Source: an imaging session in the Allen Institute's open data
# A restless eye decides which neurons see a picture

Show a mouse the same photograph hundreds of times and a neuron in its visual cortex will answer some showings strongly and ignore others. Running and arousal are the usual suspects. In this mouse the stronger explanation was where the eye was pointing. Among 591 excitatory neurons in the upper layers of primary visual cortex, knowing the gaze doubled how much of the response the picture could predict. One ordinary eye movement handed a picture to a largely different set of cells, and most visually driven cells had a different favourite picture when the mouse looked to one side. Total activity was also higher when gaze was off centre, in either direction, which remains largely unexplained.

## The circuit and the experiment

Excitatory neurons in layer 2/3 of primary visual cortex (V1) combine input from layer 4 with input from their neighbours and pass the result to higher visual areas. Each has a receptive field, a small region of the retina in which the right pattern excites it. Local inhibition keeps most of them quiet most of the time.

The neurons here lay 175 µm deep in a 148-day-old female mouse. They expressed the calcium indicator GCaMP6s and were imaged 31 times a second. The mouse had been trained to lick when a repeatedly flashed picture changed. On this day the spout was withdrawn, and she simply watched, head fixed but free to run. The eight natural pictures were not those of her training, although she had seen them in three earlier sessions. Each flash lasted 250 ms and was followed by 500 ms of grey. In one hour the picture changed 354 times and 186 flashes were omitted. Five minutes of grey screen came before and after, and a short film, shown ten times, ended the session.

A "response" below is the fluorescence a cell gained during a flash, ongoing activity included, after subtracting the glow of the surrounding axons and dendrites (the neuropil) and allowing for the fading of earlier activity. Discrete calcium events, which mostly reflect bursts of spikes, give a second and stricter measure. Activity began to rise within 100 ms of a flash. The inferred firing of visually driven cells peaked at a median of 160 ms, mostly between 100 and 320 ms. The code was sparse: a typical view of a picture raised fluorescence by an average of more than 5% in only about 15 cells.

All measurements come from this one session. Results from other work are named as such, and none of the proposed mechanisms was tested directly.

## 1. A cell's favourite picture depends on gaze

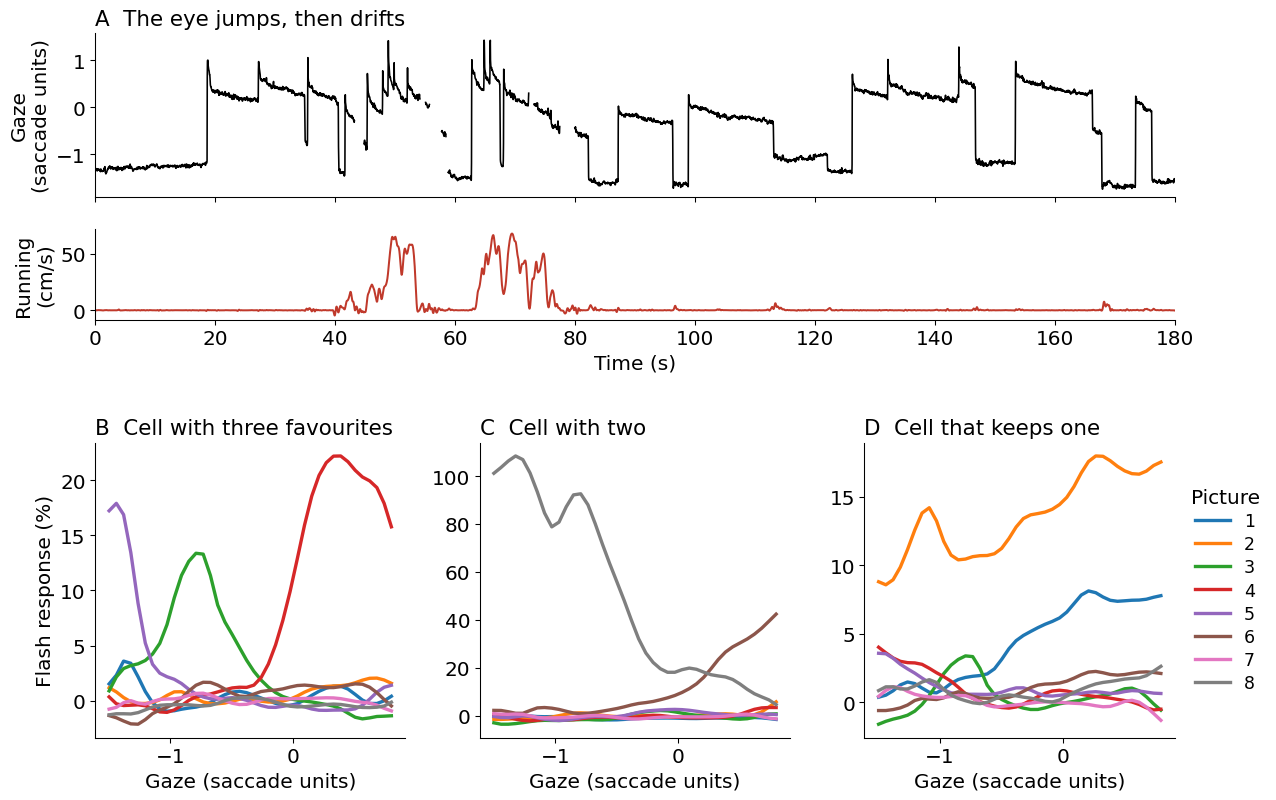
The mouse made 554 saccades, or rapid eye movements, during the hour of pictures, nearly ten a minute. A survey of 818 other Allen Institute sessions found about four a minute, typically of 6 to 7 degrees (King and colleagues, 2023), though the detection criteria differ. Her eye moved mainly horizontally and lopsidedly: 71% of saccades went one way, and between them the eye drifted slowly back (panel A). Gaze was not calibrated in degrees, so distances here are in "saccade units", one unit being her median saccade. Zero is her median eye position, and 95% of flashes fell within a span of 2.3 units.

Cells were sharply tuned within that span. The cell in panel B preferred one picture at one end of the range, a second further along and a third at the other end. The cell in panel C had two favourites. A minority, like the cell in panel D, kept their preference throughout.

In 277 cells (47%), picture and gaze together predicted more than 5% of the flash-to-flash variance in withheld trials. These are called the driven cells here. Picture alone brought only 131 cells to that level. A driven cell's response to its best picture fell by half, on average, when the eye was half a saccade from the best position, and to a fifth when it was a whole saccade away. Between independent sets of trials at the same gaze, 74% of driven cells kept their favourite picture. Between gazes about 1.3 units apart only 26% did, against 13% by chance. The 131 cells chosen without regard to gaze were steadier, at 80% and 45%.

The probable mechanism is simple. Receptive fields travel with the eye, so a saccade lays a different patch of the photograph over each one. The alternative is an eye-position signal that turns a cell's overall gain up or down. Such a gain could mimic about two thirds of the gaze effect, probably because many cells answer mainly one picture. But it cannot reorder preferences, and in about nine of ten gaze-sensitive cells it predicted responses less well than a separate gaze curve for each picture. The retinal account remains an inference, because receptive fields were not mapped and activity did not visibly slide across the imaged patch as a coherent pattern.

## 2. One saccade replaces most of the population pattern

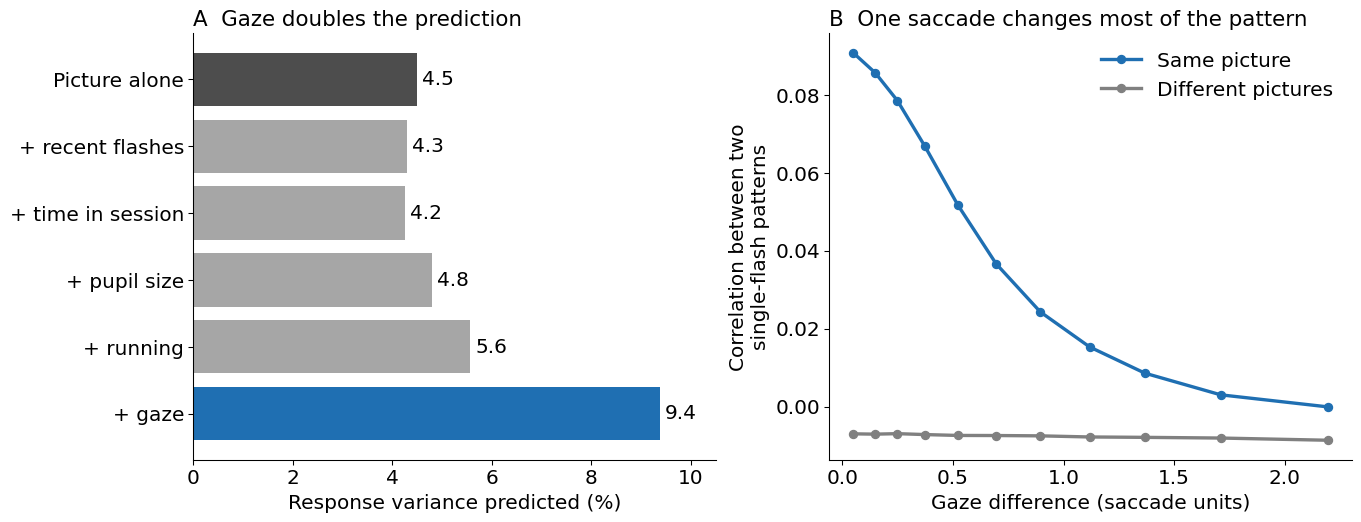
Across all 591 cells, including the nearly silent ones, picture identity predicted 4.5% of the variance of single responses. Picture and gaze together predicted 9.4%, although gaze by itself predicted under 1%. Picture and running predicted 5.6%, and picture and pupil size 4.8% (panel A; each bar adds one factor to the picture). Among the 131 cells that already looked reliable without gaze, the figure rose from 15% to 26%. Most single-flash variance stayed unexplained, and some of it is measurement noise.

Gaze helped 458 cells beyond what running, pupil and elapsed time could explain, whereas an eye record shifted in time made predictions worse. The doubling remained when the mouse was still, when brain movement was taken into account, when neuropil was subtracted more severely, and in calcium events.

Two flashes of the same picture at the same gaze evoked patterns that correlated at 0.09, a small number because single flashes are sparse and noisy. One unit apart, the correlation was 0.02, and at two units it approached the value for unrelated pictures (panel B). A shift of one unit thus removed about 70% of the picture-specific resemblance, and actual saccades, large and small together, removed about 60%. Time did much less: at matched gaze, the correlation was 0.10 for flashes a few minutes apart and 0.08 for flashes more than half an hour apart. The film gave an independent confirmation. Patterns evoked by the same moment of film correlated at 0.14 when gaze matched and at 0.04 when it differed by more than a saccade.

The population nonetheless carried the picture across the gaze range. A linear readout that had learned all gazes named the picture from a single flash 97% of the time, where chance is 12.5%. A readout that had learned only one end of the gaze range scored 98% there and about 35% at the other end. Given the picture, the cells also revealed 77% of the variance in eye position. This patch of V1 therefore encodes a particular view of a picture, and a downstream area would have to pool several sets of its cells to recognise the picture from any gaze.

## 3. Total activity is higher when gaze is off centre

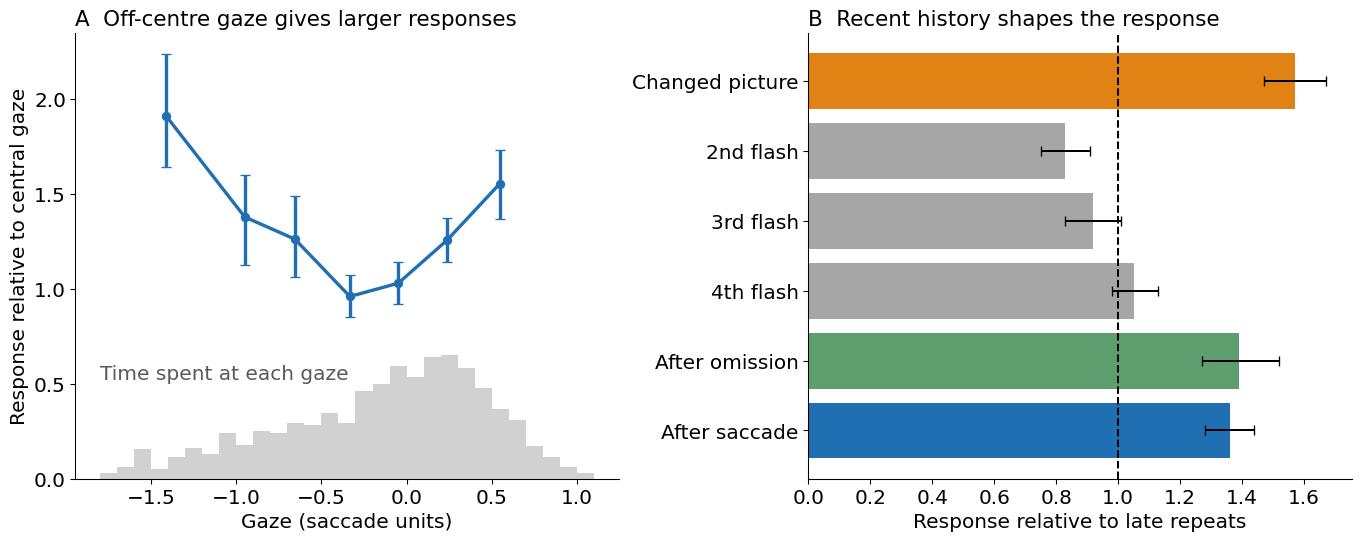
If a saccade merely exchanged one patch of photograph for another, total activity averaged over eight pictures might be roughly the same at every gaze. Instead it formed a U (panel A, with 95% intervals). With the mouse still and at least three seconds past a saccade, responses on the far (negative) side of her range were 1.75 times those near its centre (95% interval 1.56 to 1.97). On the opposite side they were 1.37 times as large (1.19 to 1.59). These ratios pool the outer gazes and allow for pupil size, time in the session and time since the last saccade. Calcium events gave 2.2 and 1.7.

The rise held for all eight pictures on the first side and for seven on the second. It appeared in both halves of the hour, and it persisted more than eight seconds after a saccade, at 1.6 and 1.3 times. It was unevenly shared: about 60% of cells rose on each side, and 30 cells, largely different ones for the two sides, supplied over half of the increase. On the grey screen, off-centre gaze did not raise the event rate, although each side was sampled only 10 to 15 times.

One guess is that familiarity is stored in retinal coordinates. Pictures familiar from training are known to evoke less layer 2/3 activity than new ones in this task (Garrett and colleagues, 2020). If the weakening is confined to the inputs that were actually used, a familiar picture seen from an unusual angle would be partly new again. The evidence is mixed. The response to a given view fell by roughly 8% with each doubling of its earlier showings that day, although exposure is hard to separate from gaze and elapsed time. Allowing for exposure reduced the far-side ratio only to about 1.5 and left the other unchanged, and the weakest responses lay about half a saccade from the most visited gaze. The content of the pictures, or the position of the screen's edges on the retina, could also produce the U.

## 4. Changes, pauses and saccades all enlarge the next response

The circuit remembered the last second or so of input (panel B above). With gaze, running and pupil accounted for, a changed picture evoked 1.57 times the response to a late repeat, meaning the fifth flash or later. The decline that followed was abrupt. The second flash undershot to 0.83, the third reached 0.92, and by the fourth the response had settled. Events gave 1.34 for the change and 0.88 for the second flash. The dip's depth depends on how fast fluorescence is assumed to fade.

Much of the extra activity came from cells outside a view's small group of strong responders. These other cells increased their fluorescence response 1.66-fold and their events 2.1-fold. About 13 cells produced an event on a change, against 8 on a repeat. For the strong responders the two measures disagreed: fluorescence gave 1.35 but events gave 0.83, so it is uncertain whether they adapted much at all.

The picture did not have to change. After one omitted flash, which lengthened the grey gap from 0.5 to 1.25 seconds, the same picture evoked 1.39 times the usual response (1.2 in events). After a saccade it evoked 1.36 times the response expected at the new gaze, and nearly twice if it came within 0.3 seconds. That boost was gone by the next flash.

A likely common cause is short-lived adaptation of the inputs just used, such as synaptic depression. A pause lets those inputs recover, while a new picture or a saccade engages fresh ones. Weakly driven cells near threshold would gain most. Adaptation need not explain the whole saccade effect, since the activity that follows saccades on a blank screen could supply about half of it.

A large response in these cells is thus ambiguous evidence that the world has changed. The passive mouse herself showed no clear reaction to changes. Her speed and pupil did not shift reliably, and saccades followed 22% of changes and 21% of repeats.

## 5. A handful of cells fill the gaps

An omitted flash produced no population burst. A small group did become more active: ten to twenty cells by fluorescence, five by events and four by both, or 1 to 3% of the population. None of the four was a driven cell. They produced events on 12 to 24% of omissions, and their event activity was three to four times that in an ordinary flash cycle and about twice that on the long grey screen. When running, the mouse herself reacted, slowing from 34 to 22 cm/s within a second, but the four cells also responded when she was still.

Their timing argues against a pure surprise signal. They began to climb in the last 150 ms or so of the ordinary grey gap, before the flash was due. A picture shut them down, and when none came they carried on until the next one. Rebound from picture-driven inhibition would produce this, although a learned sense of the rhythm cannot be excluded. VIP interneurons, a class of inhibitory cell, show a similar ramp with familiar pictures (Garrett and colleagues, 2020), so these few cells may share their input.

## 6. Running lifts many cells and suppresses a consistent minority

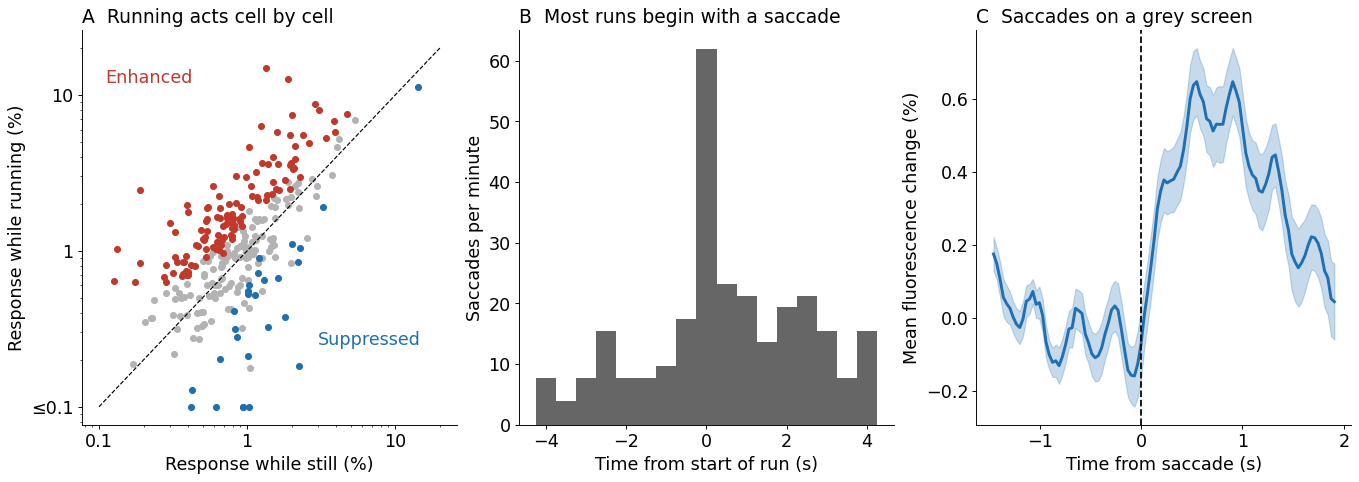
The mouse ran during 19% of flashes. Her eyes moved more during running: saccades rose from about 7 to 16 a minute, 97% of them went in one direction, and she almost stopped visiting the far side of her gaze range. Even so, the effect of running was not a by-product of gaze. The population response was 1.40 times as large during running when only pictures were matched, and 1.48 times when gaze was matched too (1.8 times in events).

Cells differed widely (panel A). Of the 277 driven cells, 115 were enhanced and at least 27 suppressed, where chance would give about seven of each. These differences were stable, with a correlation of 0.68 between separate portions of the session. The 30 most enhanced cells in one portion responded 4.8 times as strongly during running in the other. The 30 most suppressed fell to a third.

A wide pupil alone did not reproduce the increase. In the still mouse, responses with a wide pupil were about 0.8 times those with a narrow one, and events were unchanged. Pupil and time were entangled, however: her pupil widened by a third over the hour, while responses during stillness fell by a quarter. On the grey screen running barely changed event activity (1.05 times), although she ran there for less than a minute.

Running therefore seems to act on visual drive, both strengthening and prolonging it: events rose most, 2.6-fold, in the quarter second after a picture vanished. Other work shows that running recruits several classes of inhibitory neuron, in a way that depends on whether there is anything to see (Pakan and colleagues, 2016). Each excitatory cell's particular balance of added inhibition and disinhibition could set the sign of its change.

## 7. The circuit follows movements and gives little warning of them

Runs and saccades tended to start together (panel B above). Of 62 runs from rest, 42 (68%) began within half a second of a saccade, against 17% for nearby moments. Saccades in head-fixed mice are known to accompany attempted head turns (Zahler and colleagues, 2021), so both may belong to one orienting movement. Activity at a run's start therefore mixes locomotor and eye-movement effects.

The cells did not clearly anticipate either act, although a brief lead could have been missed. In the half second or so before a run, mean fluorescence changed by 0.08%, within its error of 0.11%, and afterwards it rose by about 1%. No single cell changed reliably before runs, or before saccades on the grey screen.

After saccades the circuit responded even with no picture present. Across 65 saccades on the grey screen, mean fluorescence reached half its peak in about 0.2 seconds (panel C). Its plotted height of 0.65% is uncertain, because the signal was largely shared with the neuropil and slightly stronger subtraction abolished it. Calcium events, however, rose about 1.6-fold for a second, even when the mouse was not running, though at most about 6% of cells showed this reliably on their own. In fluorescence, a few dozen cells distinguished the two saccade directions, a result that the sparser events did not confirm.

The pulvinar nucleus of the thalamus is known to send V1 a non-visual, direction-specific saccade signal (Miura and Scanziani, 2022), and it is a plausible source. A lit screen has edges that move on the retina, however, and the brain itself shifted slightly with saccades, so this session cannot establish a motor origin.

## What this patch of cortex does

These neurons appear to report what lies on their part of the retina, in a pattern that largely holds for an hour even as it weakens. Recent input and running scale that report by roughly half again, while the picture and the direction of gaze together select the cells that carry it. How far the numbers generalise is unknown, because this mouse moved her eyes often and an animal with a steadier gaze would show less of the effect. In her case, many cells that looked unreliable or unresponsive were selective for a view that the eye only occasionally supplied.

